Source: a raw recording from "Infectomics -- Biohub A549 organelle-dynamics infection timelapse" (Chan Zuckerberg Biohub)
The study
Live A549 human lung adenocarcinoma cells carrying a fluorescent organelle reporter are imaged in 3D over time on the Mantis label-free and light-sheet microscope, uninfected or infected with Zika or dengue virus.

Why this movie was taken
It is one of six Zika fields (MOI 5, all well B2) in a collection that also has 12 uninfected and 12 dengue fields with this marker; it was not chosen for what it shows. Top panel: G3BP1 (green), a cytosolic protein that gathers in stress granules. A viral sensor (magenta) is listed, but this well shows only background there, so no channel reports which cells are infected. Bottom panel: label-free phase of the same field, one plane. 44 frames, 27.6 min apart, from 4 h to 23.8 h after infection (taking the archive's hours post perturbation as the first frame); 0.183 µm per pixel. Fluorescence is a projection that may not span the whole cell depth, shown at gamma 0.7 with fixed contrast; the brightest parts can saturate. Bleaching, drift and focus are uncorrected. Fields of one well may overlap.

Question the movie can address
How, if at all, do G3BP1 distribution and cell appearance change over these hours in a Zika-exposed well?

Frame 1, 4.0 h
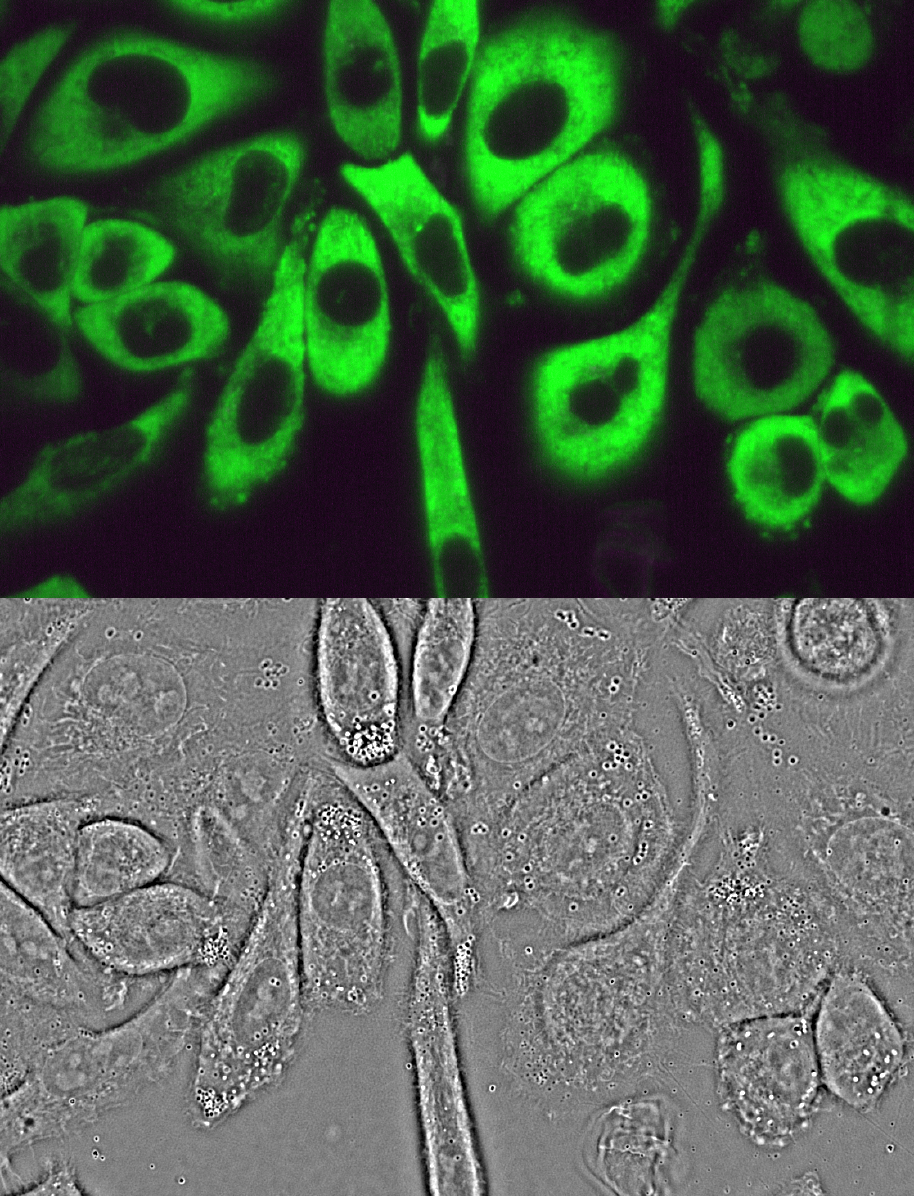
These A549 lung epithelial cells carry fluorescent G3BP1, an RNA-binding protein that is normally dispersed through the cytosol. In other work, when stress stalls translation, often through phosphorylation of eIF2α, mRNAs released from ribosomes let G3BP1 condense with them into stress granules. Zika replicates on remodelled ER membranes, and its double-stranded RNA can activate the kinase PKR and so provoke this response, yet flaviviruses, Zika included, are reported to restrain granule assembly. The movie can therefore show whether G3BP1 stays dispersed, condenses, or is lost as cells deteriorate, although nothing here marks which cells are infected.

At 4 h the cells look largely unstressed by this measure: G3BP1 fills the cytoplasm smoothly and is excluded from the nuclei. One small bright focus beside the nucleus of a central spindle-shaped cell is too isolated to call a stress granule response. Brightness differs between cells, probably reflecting reporter expression and cell thickness. Most cells are spread or elongated and attached, with nucleoli and refractile vesicles or droplets visible in phase. One rounded cell has G3BP1 throughout with no dark nucleus, so it may be mitotic or detaching, and a G3BP1-poor, crumpled body near the lower edge is probably a dead cell's remnant.

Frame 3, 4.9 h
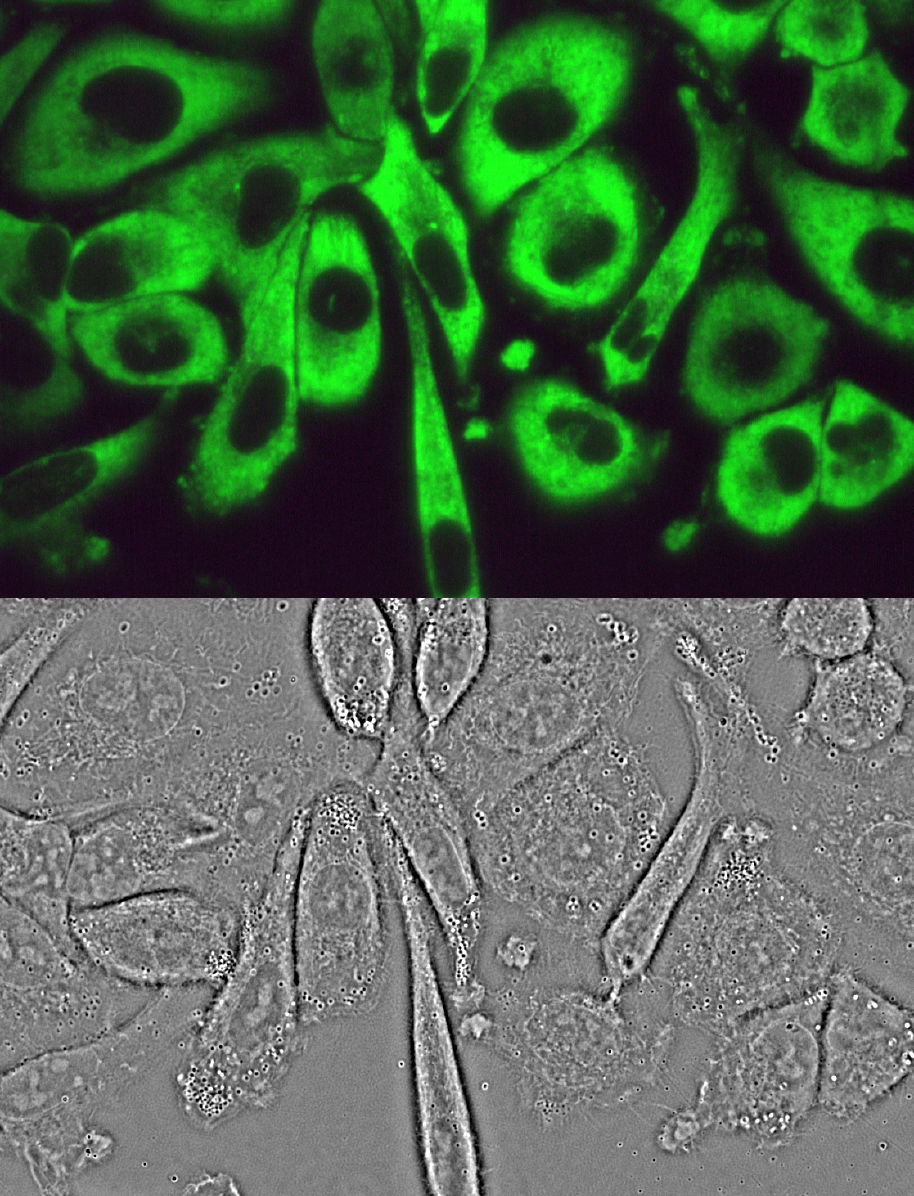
At least one of these cells appears to have divided, which argues against a general early collapse. The long-tailed cell pulled in and rounded up by 4.5 h, losing its G3BP1-dark nucleus and leaving retraction fibres and a swelling along its old process, as expected when the nuclear envelope breaks down in mitosis. By 4.9 h two attached cells occupy that territory, one oval and one stretched along the former tail, both with reformed, lobed nuclei. They are probably daughters respreading along the mother's adhesion tracks, although cytokinesis fell between frames and the elongated cell could have migrated in.

The rounded cell noted earlier is replaced by two neighbouring cells, so mitosis now looks likelier than detachment. G3BP1 remains smooth and cytoplasmic, with only isolated perinuclear specks, so there is still no stress granule response. Small G3BP1-bearing pieces outside cells are probably shed cytoplasm. The dead remnant has gone from the field.

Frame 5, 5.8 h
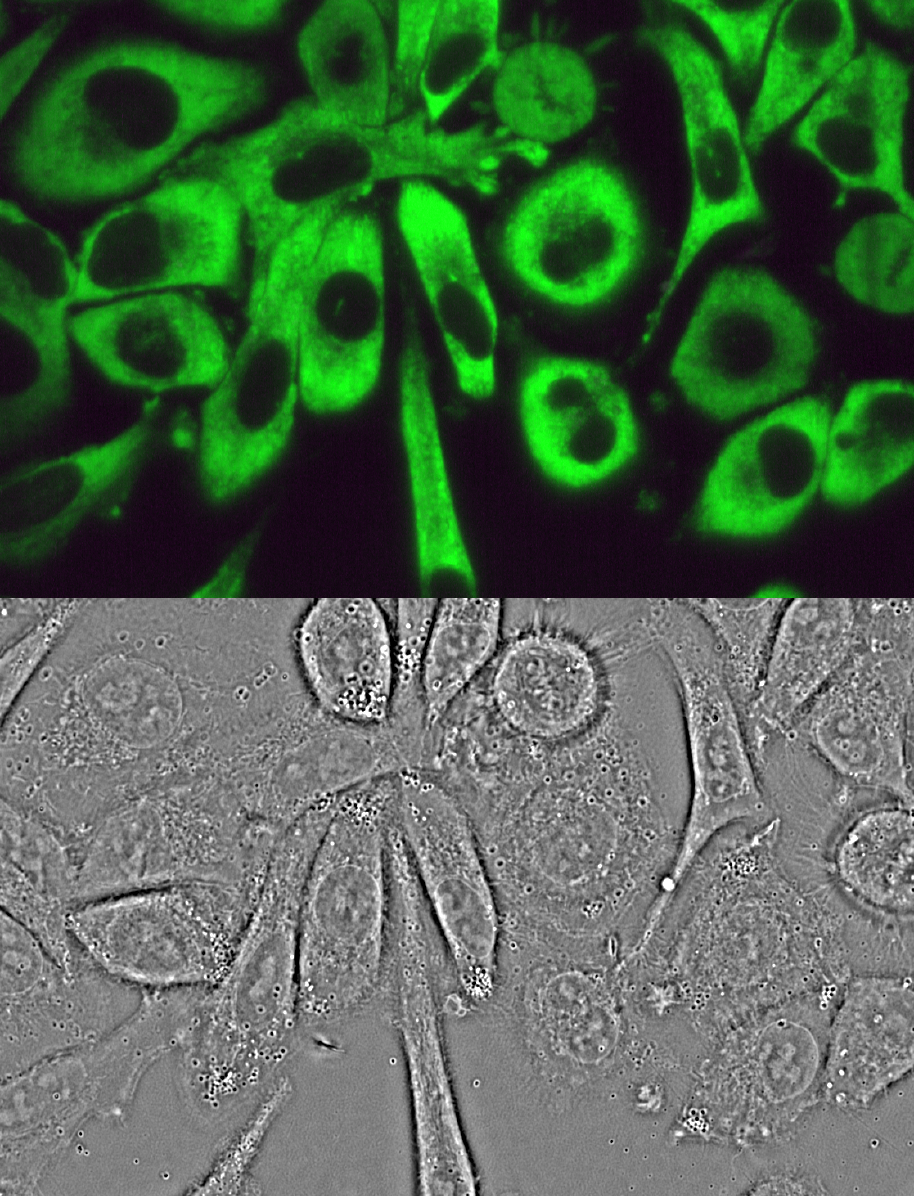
Two more cells appear to enter mitosis together, so the cell cycle is still running in this well. The large spread cell at the upper centre and one at the right edge were flat with dark nuclei at 5.4 h; by 5.8 h each territory holds a sphere fringed with retraction fibres, with G3BP1 across its interior. Nuclear envelope breakdown would explain this better than death, since neither sphere blebs. Their dimmer signal probably reflects cytosol mixing into the nuclear space and the rounder cell extending beyond the imaged depth, not G3BP1 loss.

The neighbour promptly pushes a broad, ruffled lamella into the vacated space, while the central spindle cell pulls in its upper process. The presumed elongated daughter moves away from its oval partner, its nucleus advancing roughly 30 µm and a thin, beaded tail trailing. Its nucleus is now smooth, whereas the partner's remains deeply lobed.

G3BP1 stays dispersed apart from isolated perinuclear specks, so there is still no stress granule response.

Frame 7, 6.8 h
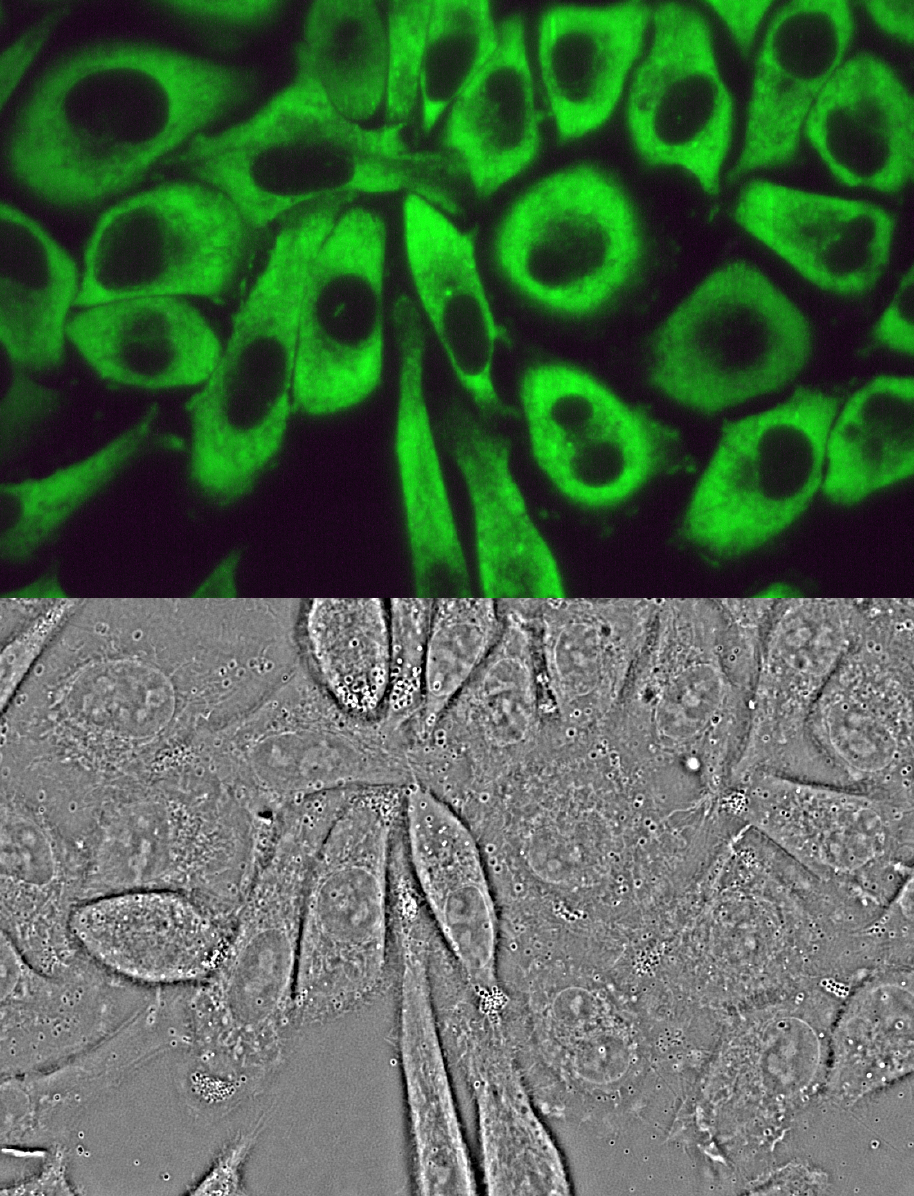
The upper central cell completes mitosis. Where one sphere stood at 5.8 h, two adjoining cells are present by 6.3 h, and by 6.8 h both are flatter with clear G3BP1-dark nuclei, as expected once the nuclear envelope reforms and excludes the cytosolic protein. Their cytoplasmic signal also recovers, supporting the view that the mitotic dimming was not G3BP1 loss. The sphere at the right edge likewise gives way to a spread, nucleated cell. A second cell appears below it at the edge, but whether it is the sister is uncertain. Meanwhile the neighbour withdraws its ruffled lamella as the new daughters spread.

The presumed elongated daughter reels in its beaded tail and broadens, probably as its rear adhesions release. Its oval partner puts out a small lamella; its two nuclear profiles now look nearly separate, so it may be binucleate. Another elongated cell migrates in from below.

G3BP1 stays diffuse with a few perinuclear specks, so still no stress granule response.

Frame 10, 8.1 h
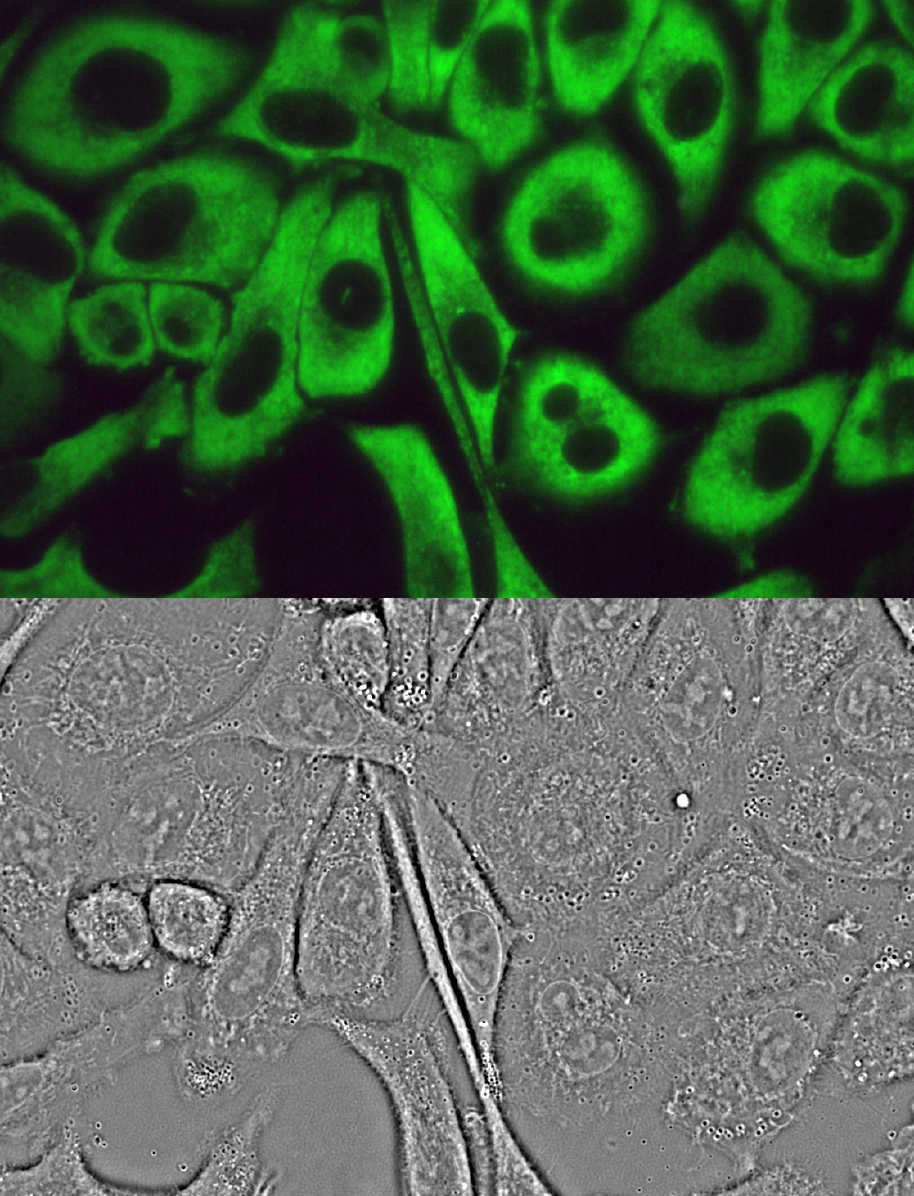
Mitosis continues, and this time one division can be followed almost from start to finish. The oval cell at the left is still attached with a dark nucleus at 6.8 h. By 7.2 h it is a sphere with G3BP1 across its interior, and by 7.7 h it is two round, blebbing cells. At 8.1 h the largest blebs have gone and the pair adjoin, with G3BP1 again partly excluded from small nuclei, though fine blebs remain on one daughter. Such blebbing fits cortical contraction around cytokinesis, not apoptosis. The rounded cell at the upper edge gives way to a smaller, nucleated cell, so it probably divided too, with its sister outside the field.

Below the central spindle cell, one elongated cell withdraws its leading process and becomes blunt, while its neighbour extends a thin process, roughly 60 µm long, along the spindle cell's flank.

The suspected binucleate cell now shows two well-separated nuclei, strengthening that reading. A persistent G3BP1-bearing rod within another nucleus is probably cytoplasm in an envelope fold. G3BP1 otherwise stays diffuse with sparse specks; there is still no stress granule response.

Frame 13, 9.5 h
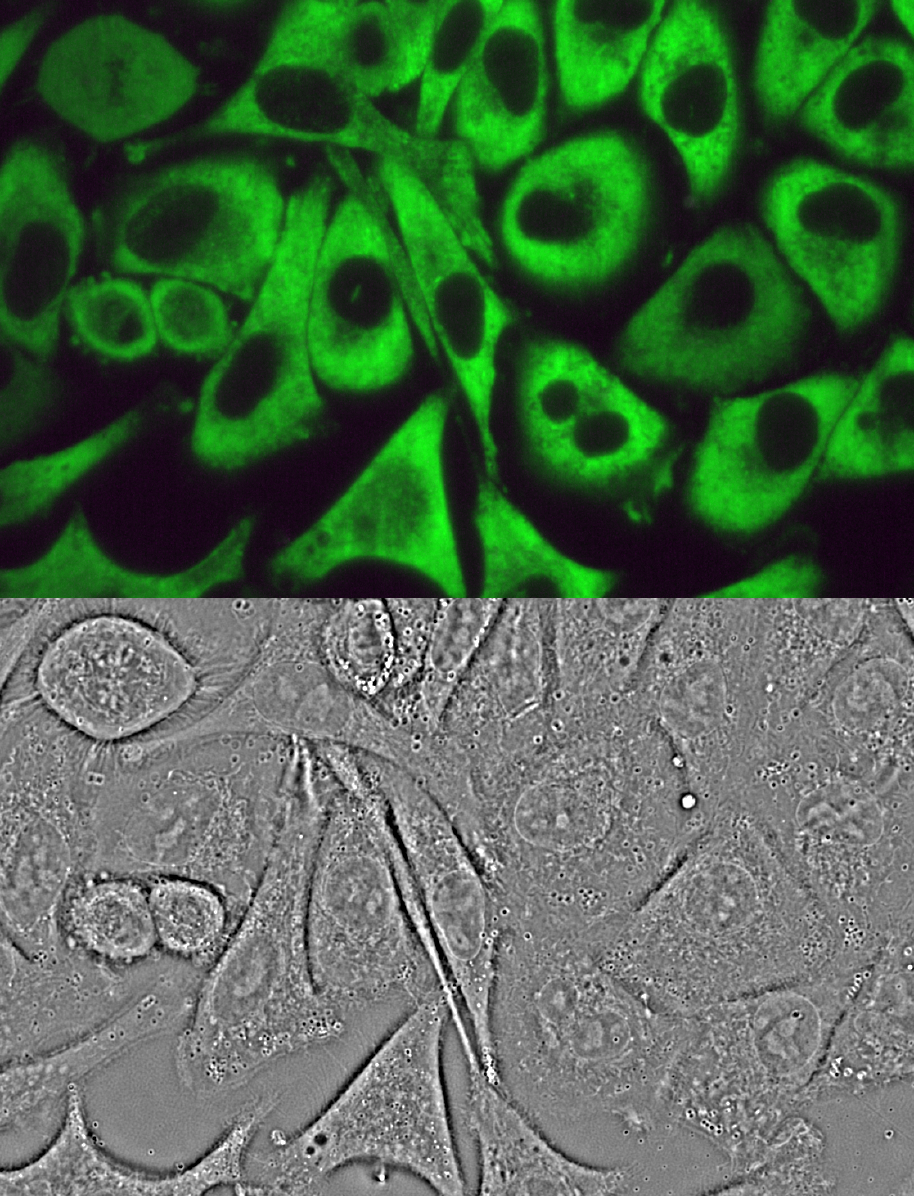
Division continues into the tenth hour: the large, flat cell at the upper left enters mitosis. It is still spread with a dark nucleus at 9.1 h, but by 9.5 h it has rounded up on a fringe of retraction fibres. G3BP1 now fills its interior more dimly, apart from a faint darker central band, probably condensed chromosomes excluding the protein near metaphase.

The daughters at the left re-establish nuclear exclusion of G3BP1 but remain round for well over an hour, whereas the upper central pair flattened promptly. Fine surface blebs persist on them throughout, most clearly on the outer daughter; crowding or weak adhesion could delay respreading, and early damage cannot be excluded.

Below the spindle cell, the blunt cell extends upward, ruffles sideways, then spreads into a triangle with a concave free edge, suggesting tension between adhesions. The neighbouring long process thins toward its base. G3BP1 stays diffuse with sparse specks, so there is still no stress granule response.

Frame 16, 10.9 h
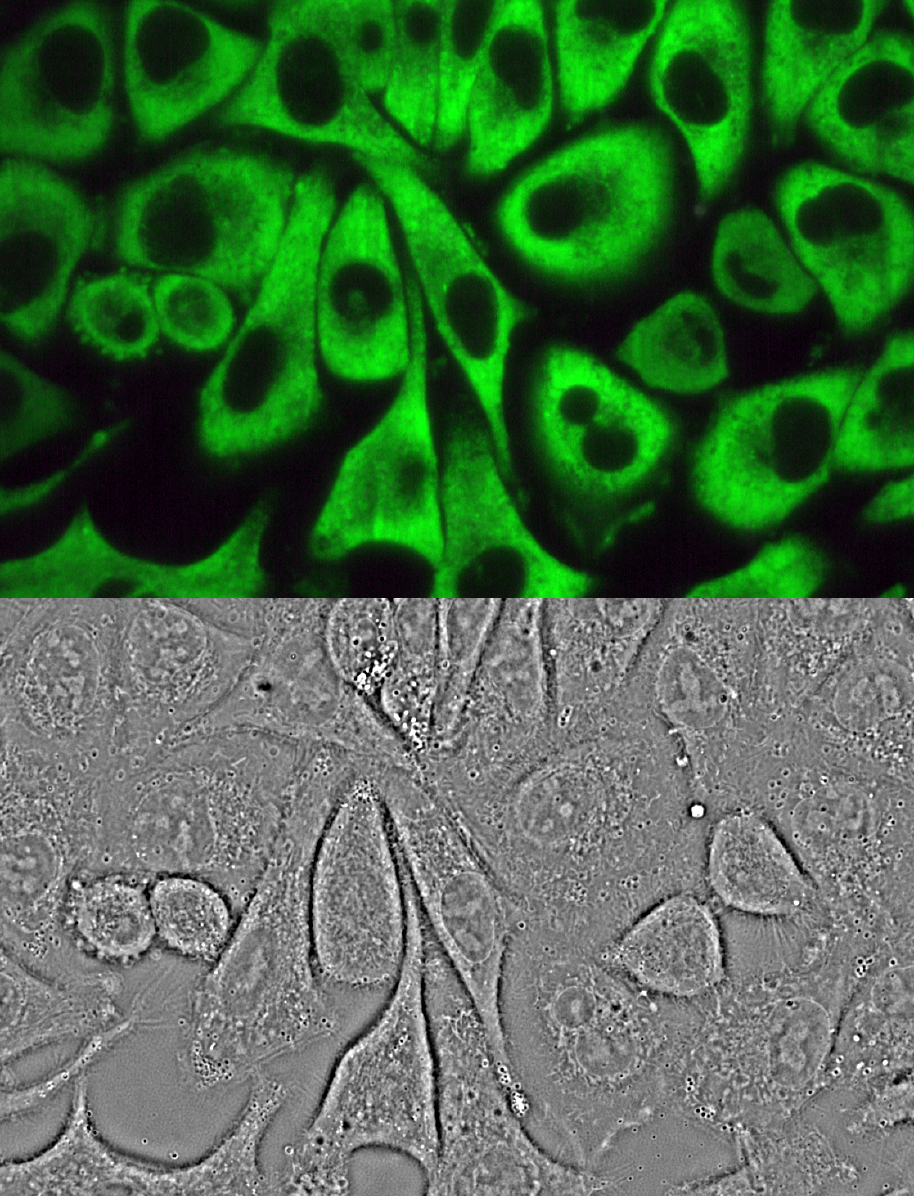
Two more cells complete mitosis quickly. The upper-left cell, near metaphase at 9.5 h, has given way to two nucleated cells by 10.0 h, and both are flat with large G3BP1-dark nuclei by 10.9 h. At centre right, a dim, flat cell still attached at 10.0 h becomes a sphere by 10.4 h, with a jagged dark band that fits a metaphase plate excluding G3BP1. By 10.9 h it has split into two daughters about 20 µm apart, tethered by retraction fibres, their dark crescents probably re-forming nuclei. Against this pace, the blebbing left pair, still round about three hours after dividing, looks increasingly abnormal, though nothing shows infection or death.

The cell with the intranuclear rod narrows and thickens, and the rod becomes a rounded patch, consistent with a changing envelope fold; it may be preparing to divide. Below, the neighbour's long process is lost by 10.4 h, and the triangular cell extends its apex along that path.

G3BP1 remains diffuse, with no stress granule response.

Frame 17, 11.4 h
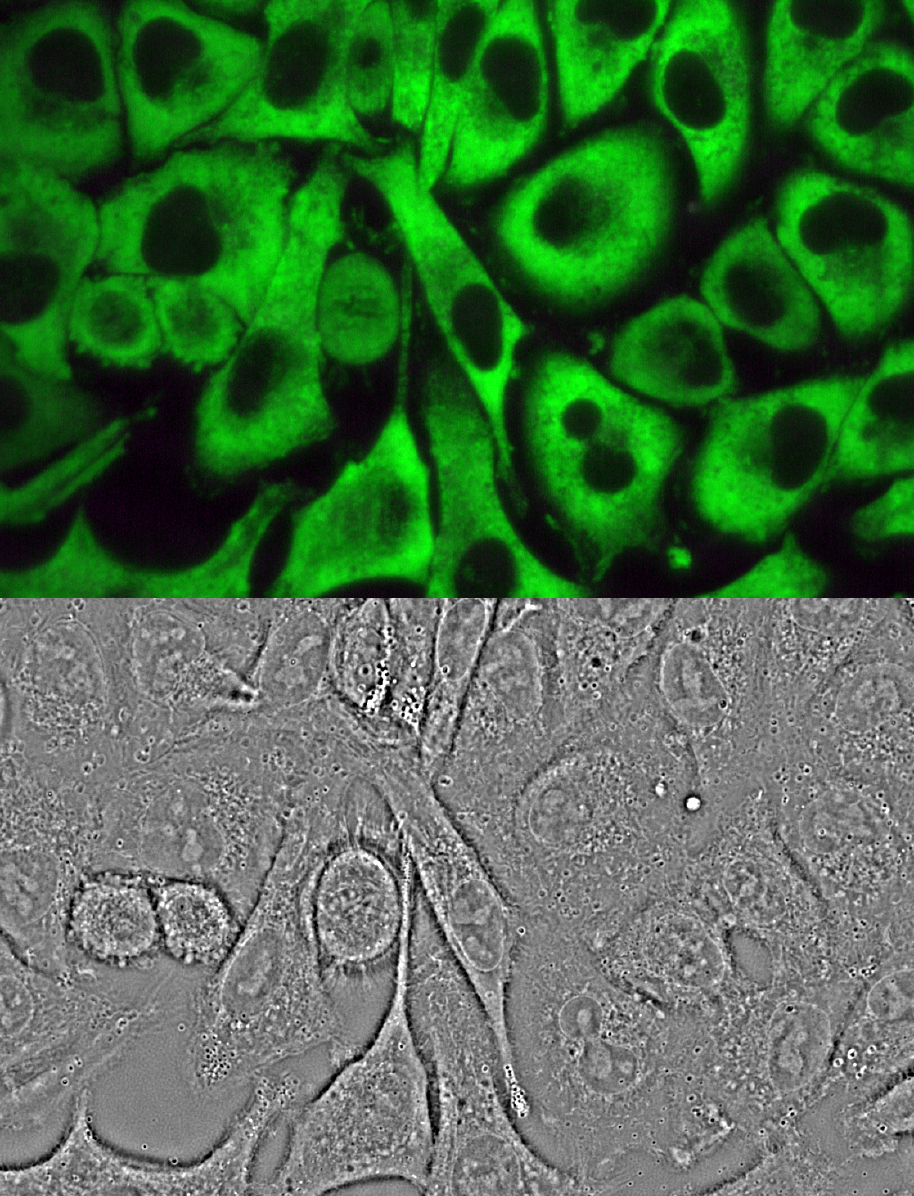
The cell with the G3BP1 patch inside its nucleus enters mitosis, as suspected. Between 10.9 and 11.4 h it loses its dark nucleus and rounds up, leaving retraction fibres at both former ends. G3BP1 now fills the sphere more dimly, except for ragged dark streaks across its middle, probably chromosomes gathering at the metaphase plate. The plate lies across the mother's old long axis, so the spindle probably runs along that axis; in other cells, retraction fibres help set this orientation.

The centre-right daughters flatten within one interval, with nucleoli visible in phase and G3BP1 largely excluded from their nuclei. The left pair remains round and blebby, so its failure to respread looks specific to those cells rather than general in the well.

The triangular cell's apex thins to a thread while its body broadens and its free edge advances downward, suggesting reversed migration. Bright G3BP1-bearing clumps lie outside cells, probably shed cytoplasm; within cells there is still no stress granule response.

